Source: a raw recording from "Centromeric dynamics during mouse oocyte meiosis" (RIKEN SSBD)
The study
Confocal time-lapses of mouse oocytes in meiosis, on SUMO, PIAS ligases, Sgo2 and PP2A at centromeres, and on centromeric cohesion.

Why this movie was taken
It is one of several recordings of oocytes expressing mNeonGreen-PIAS(dn)-Rec8f-CENP-C, a dominant-negative PIAS tethered to kinetochores through what is, by its name, a cleavable Rec8 fragment. A companion set uses a version named non-cleavable (nc). Nobody chose this recording for what it shows, so it may be uneventful. Left panel: fluorescence, a maximum projection of 10 planes 2.6 µm apart, so depth is lost; green is mNeonGreen on the fusion, magenta is H2B-mCherry (chromosomes). Right panel: transmitted light, middle plane only. 0.119 µm per pixel, field 30 µm; 147 frames about 6.02 min apart, 0 to 879 min. The stage at the first frame is not recorded, and no stimulus time is given. Images are smoothed (gamma 0.8), with one fixed contrast per channel for this movie, so a weak channel can show mostly background. Bleaching is uncorrected. Eight frames are missing and black. Jumps of the whole field are probably the microscope re-centring on the chromosomes.
Question the movie was meant to answer (inferred from the record): how do the chromosomes and the tethered fusion's signal behave over time in an oocyte expressing the construct named cleavable?

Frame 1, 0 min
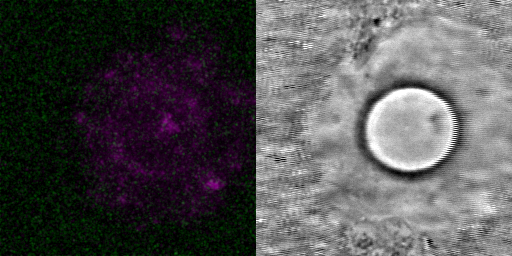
The oocyte is still arrested in prophase of meiosis I, with its germinal vesicle intact. Transmitted light shows a smooth nucleus around one large, refractile nucleolus about 10 µm across, and H2B-mCherry gives a faint nuclear haze with a few brighter patches, so the chromatin is not yet condensed into separate bivalents.

When such an oocyte resumes meiosis, CDK1 activation normally dissolves the nucleolus and nuclear envelope, the bivalents condense, and a spindle assembles and aligns them. Separase then cleaves Rec8 cohesin along the arms at anaphase I, separating homologs. Sgo2-PP2A protects centromeric Rec8, keeping sister chromatids paired until meiosis II.

The experiment uses CENP-C to bring dominant-negative PIAS to kinetochores, presumably to disturb local SUMO ligation. The Rec8 fragment should be a separase-sensitive link: if it is cut, the part beyond the cut should leave the kinetochore. Which part carries mNeonGreen is suggested only by the name's order, which would put it on the released side. Falling signal would need separating from bleaching.

For now, mNeonGreen shows no centromeric foci above noise. The fusion may be scarce, perhaps still being translated if introduced as mRNA, or too dispersed to detect.

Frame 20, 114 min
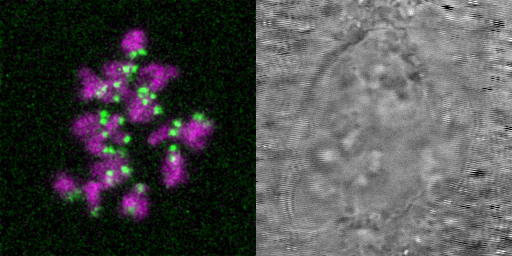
The oocyte has resumed meiosis and entered prometaphase I. Its nuclear outline and nucleolus persist at 66 min while H2B-mCherry chromatin is already gathering into strands. By 72 min the smooth boundary has given way to an irregular one and the nucleolus has collapsed to a small refractile remnant, traces of which are still seen at 90–102 min. This is germinal vesicle breakdown, probably driven by CDK1. The chromatin then compacts quickly into discrete, stubby bodies, consistent with bivalents, still scattered rather than aligned.

mNeonGreen foci emerge faintly at 78 min and are strong by 90 min, often paired and at chromosome ends, where mouse telocentric chromosomes carry their centromeres. The tether therefore appears to reach kinetochores. The timing suggests breakdown gave the fusion access, though continuing translation or kinetochore maturation could contribute. Many foci now face the interior of the group with arms outward, as when chromosomes spread around an early spindle, which is unlabelled here. The bright foci give no sign of Rec8-fragment cleavage, as expected before separase activation.

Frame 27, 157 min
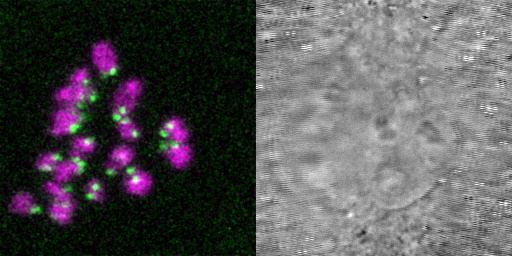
The oocyte is still in prometaphase I: its bivalents are separating from one another and compacting, without yet forming a metaphase plate. At 114 min several chromosomes overlapped in the middle of the group. By 144–157 min most lie in loose rows around a largely chromosome-free interior, as shorter, smoother bodies with denser H2B-mCherry, probably through continued condensin-driven compaction.

Most mNeonGreen foci still face that interior, with arms outward. In other mouse oocytes, chromosomes move onto the surface of an early microtubule ball, arms pushed outward, before biorienting. That probably explains this layout, though the spindle is unlabelled and the projection hides depth. Many bivalents carry their foci on one side rather than at opposite ends, so stable biorientation seems uncommon so far.

Transmitted light still shows a granule-poor zone with a curved border, probably the former nuclear region not yet invaded by organelles. The tethered fusion remains on kinetochores, with no clear loss that would suggest Rec8-fragment cleavage.

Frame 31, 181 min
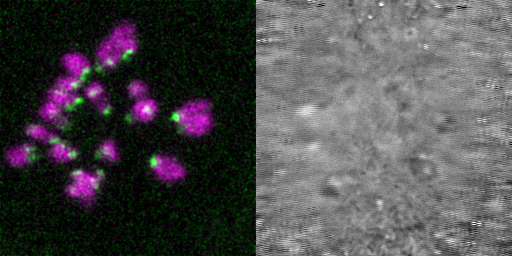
The oocyte remains in prometaphase I, with its bivalents still moving outward around an emptier centre rather than gathering into a plate. Those on the sparser side moved apart from the main group, including one that was close to the interior bivalents at 157 min and is now well clear of them. Their mNeonGreen-marked centromeres still point inward, and two lead as bright, tapered tips. This suggests that kinetochores are being held or pulled toward the centre while arms are pushed out, probably by spindle microtubules and chromokinesins. Both homologs' centromeres may face the same way, though projection can merge separate foci.

One small interior bivalent differs: at 175–181 min it lies stretched between foci at opposite ends, a hint of early bipolar attachment.

The curved border of the granule-poor zone is lost after 163 min and the centre looks more granular, consistent with cytoplasm mixing in, although a focus shift could contribute. Kinetochores keep the fusion, with no sign of cleavage.

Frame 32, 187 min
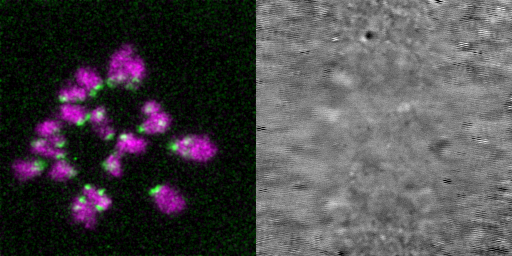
The oocyte is still in prometaphase I, and its bivalents are shifting by small amounts without forming a plate. Over these 6 min no clear common movement emerges: any shared turn is only about 6°, no larger than the apparent swings between other neighbouring frames, so the group is neither spreading further nor convincingly rotating.

The small interior bivalent keeps mNeonGreen-marked centromeres at opposite ends, still about 3 µm apart, strengthening the case for bipolar attachment without proving tension. Most outer bivalents still point centromeres inward. One on the sparser side now shows a second focus behind its leading tip, supporting both homologs' centromeres facing the same way, as in an unstable early attachment.

An additional chromosome body appears in the interior. It probably entered the imaged depth or separated from an overlapping neighbour; a depth change would also explain why some centromere foci sharpen while others blur. The fusion stays on kinetochores, so nothing suggests cleavage.

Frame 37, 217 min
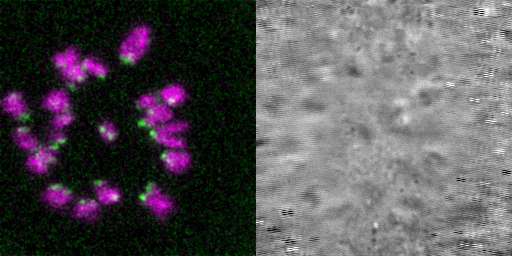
The oocyte is still in prometaphase I, and its bivalents have cleared the interior to form a ring, with no increase in the group's overall width of roughly 22 µm. From 199 to 217 min the stretched bivalent joined one side and its interior neighbour the other. Known mouse oocytes pass through a similar arrangement, the prometaphase belt, as chromosomes are pushed to the spindle surface before biorienting. This ring is probably that belt seen near end-on, though the projection and unlabelled spindle leave a shell possible.

The stretched bivalent kept centromeres at opposite ends until about 205–211 min, then became hard to follow among neighbours, so its bipolar attachment remains unproven.

One small chromosome body, probably the one that appeared at 187 min, stays central with two foci about 1 µm apart. It could be a bivalent viewed obliquely, or a univalent.

Most ring centromeres still face inward. Some mNeonGreen foci look softer at 217 min, but depth or bleaching could explain this, and nothing indicates cleavage.

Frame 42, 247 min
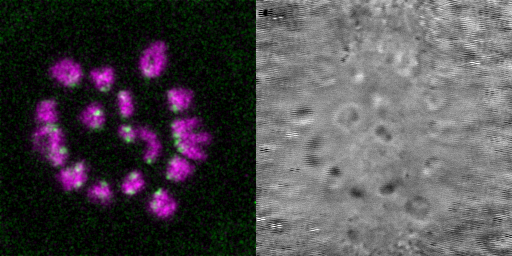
The oocyte remains in prometaphase I, with a few bivalents drawn back into the ring's interior while most stay around the rim. The group tightens slightly, from roughly 22 to 21 µm across, but no plate forms.

The clearest change is a long, curved bivalent that separates from a crowded side by 229 min. It has mNeonGreen-marked centromeres at both ends, and its arms bow outward between them. By 241–247 min it looks straighter and probably longer, although its inner tip now abuts the small central body. This would fit kinetochores being pulled apart while chromokinesins push the arms outward, an attempt at biorientation that is not yet proven.

Two other bodies also move inward. The small central one keeps its paired foci. On many rim bivalents, foci now overlie the chromatin as pairs rather than marking the inner edge, suggesting tilting, perhaps toward a spindle axis along the line of view, although projection obscures this.

Kinetochores retain the fusion, so there is still no sign of cleavage.

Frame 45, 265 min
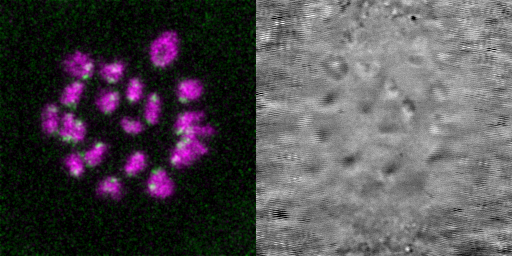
The oocyte is still in prometaphase I. Its bivalents keep drawing inward from the rim, and the group is now roughly 20 µm across, a more evenly filled disc than a ring. If the spindle points toward the viewer, as the earlier ring suggests, this could be a belt filling in to become a plate seen face-on; the projection cannot show whether the bivalents lie in one plane.

The curved bivalent straightens by 253 min, then becomes shorter and thicker, with clear mNeonGreen-marked centromeres at opposite ends, about 3 µm apart, at 259–265 min. Bipolar attachment could straighten it this way, but shortening suggests relaxation or tilting in depth rather than steadily rising tension. It also separates from the small central body by 265 min, so that contact was temporary or only apparent.

One body on the crowded rim resolves into two. With about 19–20 bodies now countable, near the 20 bivalents expected, overlapping bivalents moving apart is likelier than homologs separating. The outermost body shows a hollow centre, consistent with a ring bivalent held by crossovers near both ends.

The central body's foci fade while those elsewhere persist. Depth or orientation could explain this, so it is not evidence of cleavage.

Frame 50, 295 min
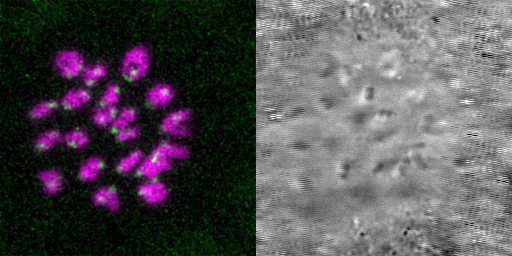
The oocyte is still in meiosis I before anaphase, and more of its bivalents appear to be testing bipolar attachment. Whether they already share a plate cannot be told from this near end-on projection, in which a plate would look like a disc of separate bodies. Several now carry mNeonGreen-marked centromeres at or near opposite ends, and many long axes lean the same way, as expected if kinetochores are being pulled along an emerging spindle axis. The match is incomplete: the ring-shaped bivalent at the edge of the group still has two neighbouring foci at its inner end.

Four interior bivalents draw together into a loose central cluster, the once-curved one again touching the small central body. They could be congressing, but the projection may merge different depths.

On one side, a broad body with several foci resolves into two by 289 min, and these lie about 3 µm apart at 295 min. About 20 bodies are now countable, so overlapping bivalents separated and homologs probably remain joined.

The central body's foci return by 277 min, so their earlier fading was probably depth or orientation, not cleavage.

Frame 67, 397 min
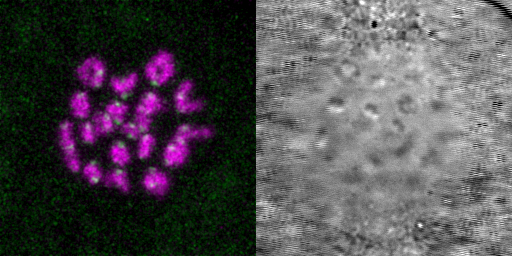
The oocyte holds its bivalents together in meiosis I for another 100 min, reorienting them and packing them into a smaller disc. The group tightens from about 19–20 to 18 µm across, while several bivalents gather loosely in its centre. This could be late prometaphase or a plate viewed obliquely; depth is lost, so alignment cannot be judged.

At 313–331 min many bivalents share a lean, and one on the lower rim holds mNeonGreen-marked centromeres at opposite ends, about 3 µm apart. That arrangement is no longer clear by 349 min. Bivalents on one flank then turn until two lie end to end along the rim by 379–397 min. The apparent spindle axis therefore changes; the unlabelled spindle may have turned, or attachments may be releasing and reforming.

Some rim bivalents still splay their arms outward. A second rim bivalent now looks ring-shaped, so crossovers and arm cohesion probably remain intact. Kinetochore foci keep weakening steadily, with no abrupt loss; bleaching, depth or slow loss of the fusion could explain this, and nothing indicates cleavage.

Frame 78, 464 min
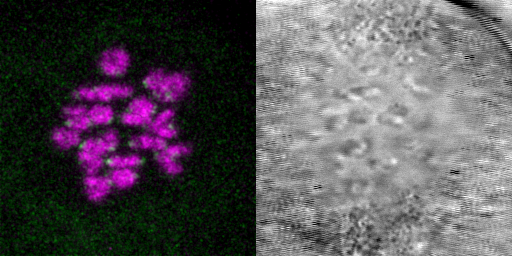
The oocyte now pulls many bivalents along a shared axis, so it is in late prometaphase or already metaphase I. A common lean returns by 421 min. Between 433 and 452 min the group crowds and the bivalents become longer and nearly parallel, several with mNeonGreen-marked centromeres at opposite ends. One still spans about 4 µm at 464 min, beyond the roughly 3 µm seen earlier. This is the strongest sign yet of bipolar attachment under tension.

The shared axis swings as it forms, so the spindle probably tilted from near end-on to an oblique view, although it is unlabelled. The short parallel dashes seen in transmitted light look like the bivalents themselves rather than spindle fibres.

Bivalents appear at different positions along the projected axis, and a V-shaped body on one flank keeps its arms pointing outward. Some may be unaligned, but a tilted plate would spread out in the same way in a depth projection, so poor congression is not established. Foci dim by 464 min but persist. Without homolog separation, bleaching, depth or gradual loss of the fusion is as plausible as cleavage.

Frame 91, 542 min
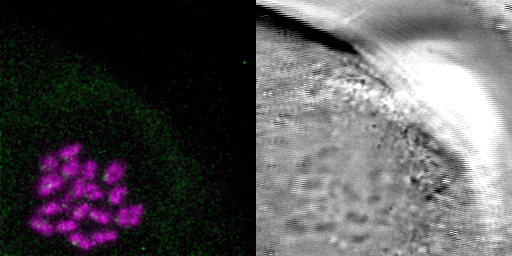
The oocyte enters anaphase I: its homologs separate between 530 and 542 min, about 7.7 h after nuclear breakdown. Until 530 min the bivalents hold a shared axis within a group about 16 µm across, rocking together between 476 and 518 min. At 536 min the stubby bivalents give way to many smaller bodies, more than 30 of them. At 542 min about 20 small bodies remain, in a group about 13 µm across, and the total H2B-mCherry signal has fallen to about 55% of its earlier level. That is what one homolog set, 20 dyads, should contain; its partner set has probably moved out of the imaged field or depth, because the spindle was tilted toward the viewer. The cortex comes prominently into view as the oocyte changes outline.

Such a division implies that separase has cut arm cohesin and that enough bivalents were bioriented to pass the checkpoint, so the spread arrangement beforehand was probably a metaphase plate seen obliquely.

mNeonGreen foci are faint but not absent at 530–542 min. They had been fading steadily for hours, so this weak signal shows no separate cleavage step.

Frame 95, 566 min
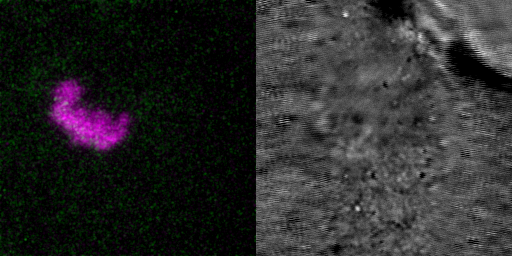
The oocyte completes anaphase I and packs its retained homolog set into one compact chromatin band. About 20 small bodies, already a single set, lie 12–13 µm across at 548 min, crowd together by 554 min and merge by 560 min; at 566 min the curved band is roughly 10 µm long and 4 µm thick. H2B-mCherry stays at about a third of its level before separation, partly because overlapping chromosomes are under-counted in a projection, so the other set has not come back.

This is telophase-like clustering rather than a metaphase plate: dyads draw together at the pole that stays in the oocyte. At the same time the cortex indents at 554–560 min, and by 566 min a cleft separates the oocyte from a rounded body beside it. This fits extrusion of the first polar body, whose chromatin would lie outside the field.

mNeonGreen foci are barely above noise at 548–560 min and slightly clearer at 566 min as the chromosomes condense and return to the imaged depth. The dip coincides with dimmer chromatin and a moving cell, so it cannot be read as kinetochore-specific cleavage.

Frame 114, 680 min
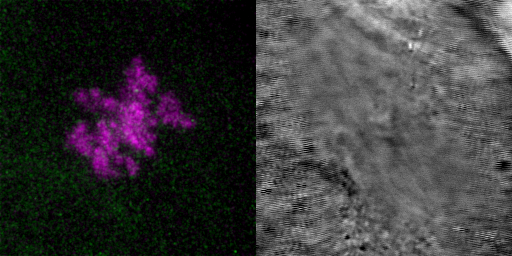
The oocyte passes through the pause between divisions and starts meiosis II, spreading its dyads again. The chromatin band stays compact from 566 to 602 min. At 590–596 min a second patch of H2B-mCherry enters the field beyond the cortical cleft, probably the first polar body's chromatin. In other mouse oocytes, completing meiosis I takes about 40 min and the interkinesis pause another 40 min before chromosomes individualise (PMC6680117); here the band starts to loosen at about 608 min, some 70 min after anaphase onset.

By 626 min the chromatin is drawn out to roughly 21 µm, and by 644 min it lies in two unequal masses plus smaller bodies. These regather by 662–680 min into an irregular, many-lobed cluster about 15 by 12 µm. Total H2B-mCherry stays near half its meiosis I level, so this is one homolog set rearranging, not a failed anaphase or another division. A new spindle is probably pushing and pulling the dyads; faint streaks may be its fibres.

mNeonGreen foci lie along the band at 572–602 min, clearer than just after separation, so some fusion remains after anaphase I. They weaken again as the chromosomes spread.

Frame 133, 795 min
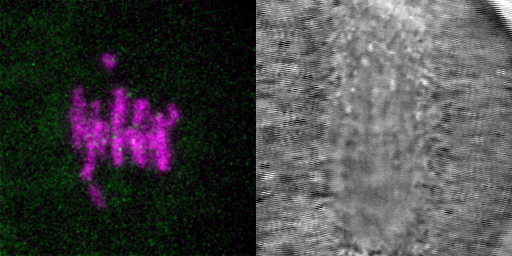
The oocyte has built a meiosis II spindle and is bringing most chromosomes to its equator. The irregular cluster persists through 728 min. By 740 min a streaked, granule-poor barrel about 10 µm wide appears, and by 795 min most chromosomes lie as parallel bars along its axis, some about 9 µm long, probably several chromosomes overlapping end to end. In other mouse oocytes congression in meiosis II takes about 70 min (PMC6680117); here stray bodies appear toward the poles from 740 min, and a few remain off the plate at 795 min, roughly three hours after the chromosomes began to spread.

The strays are small: each typically holds about 3% of the oocyte's H2B-mCherry signal, closer to the 2.5% expected of a single chromatid than the 5% of a dyad. Some sisters have therefore probably separated early, through lost centromeric cohesion. Single chromatids cannot attach to both poles stably, which would explain why they wander. The tethered dominant-negative PIAS could contribute, but one cell cannot show it.

A few faint mNeonGreen foci lie within the bars, near noise, so some fusion probably persists on kinetochores.

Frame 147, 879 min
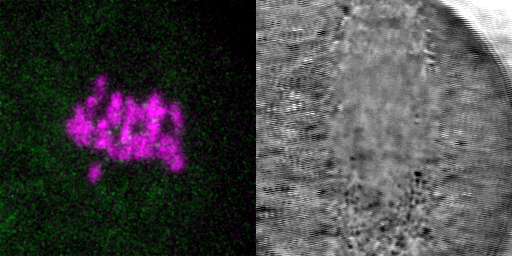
The oocyte keeps its meiosis II spindle but cannot hold all its chromosomes at the equator, and it does not divide again, as expected of an unfertilised egg arrested at metaphase II. Most chromosomes stay in a broad, untidy plate, while stray bodies appear on both poleward sides: several on one side at 825 min, two on the other at 837 min, and one on each at 879 min. The changing number suggests chromosomes leaving and rejoining, as if attachments were unstable, though identities cannot be followed. At 867 min the plate and granule-poor barrel tilt together, then swing back, so the spindle is probably rocking.

Isolated strays mostly still hold about 3% of the chromatin signal, so many are probably single chromatids separated before anaphase II; a few larger ones could be dyads or overlapping pieces. Their persistence shows that alignment is still not corrected more than five hours after anaphase I.

mNeonGreen foci persist near noise. Their gradual fading was already nearly complete before anaphase I, so this movie does not establish cleavage at separase activation.

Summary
After leaving prophase arrest, a mouse oocyte must attach homologous centromeres to opposite spindle poles before separase cuts arm cohesin. This oocyte's germinal vesicle broke down at about 66–72 min as its chromatin condensed, and the mNeonGreen fusion appeared on kinetochores by 78–90 min. Bivalents spread around an emptier interior, forming a belt-like ring by 217 min, then filled a shrinking disc, with many sharing an axis by 433–464 min. Homologs separated at 530–542 min: bodies became smaller, about 20 remained, and total H2B-mCherry fell to about 55%. The cortex furrowed, and the retained set clustered into a compact band until about 602 min, while a second chromatin patch beyond the cleft, probably polar body chromatin, briefly entered the field. The dyads then spread (608–644 min), regathered, and lay on a meiosis II spindle visible from 740 min. Stray, mostly chromatid-sized bodies persisted to 879 min, with no second division.

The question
The movie answers partly: it shows how the chromosomes behave and where the fusion goes, but not whether the fusion is cleaved. Foci are strongest at 90–150 min and then fade smoothly, halving about every 2.2 h, so most of the loss precedes anaphase I. No kinetochore-specific drop stands out at separation; weak foci lie on the retained chromosomes at 572–602 min and near noise afterwards. Three companion oocytes with the cleavable version and two with the non-cleavable version show similar fading before anaphase I. Where the chromosomes could be followed afterwards, with either version, foci also remained detectable after it, so fading alone cannot report cleavage. Incomplete cleavage, or release of only part of the fusion, remains possible.

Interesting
1. Bivalents looked poorly aligned for hours, yet homologs separated together about 7.7 h after breakdown. The spread disc was probably a plate tilted toward the viewer. I am confident of the division but not of alignment quality. Tubulin imaging and full three-dimensional stacks would test this.

2. Stray bodies in meiosis II hold about 3% of the chromatin signal each, nearer to a chromatid (2.5%) than a dyad (5%); isolated dyads in two companion cleavable oocytes measure about 5%. Some sisters probably separated early, which fits weakened centromeric cohesion and may reflect PIAS inhibition. Strays in one non-cleavable oocyte were also chromatid-sized. Confidence is moderate, because overlapping chromosomes bias the totals. Chromosome spreads, Rec8 staining and an untethered control would test it.

3. Centromeric foci became visible only around nuclear breakdown, so the fusion may be kept out of the nucleus in prophase. Continuing translation is equally plausible, since H2B-mCherry was also faint initially. Confidence is low. Holding oocytes in prophase with milrinone for longer after expression would test it.

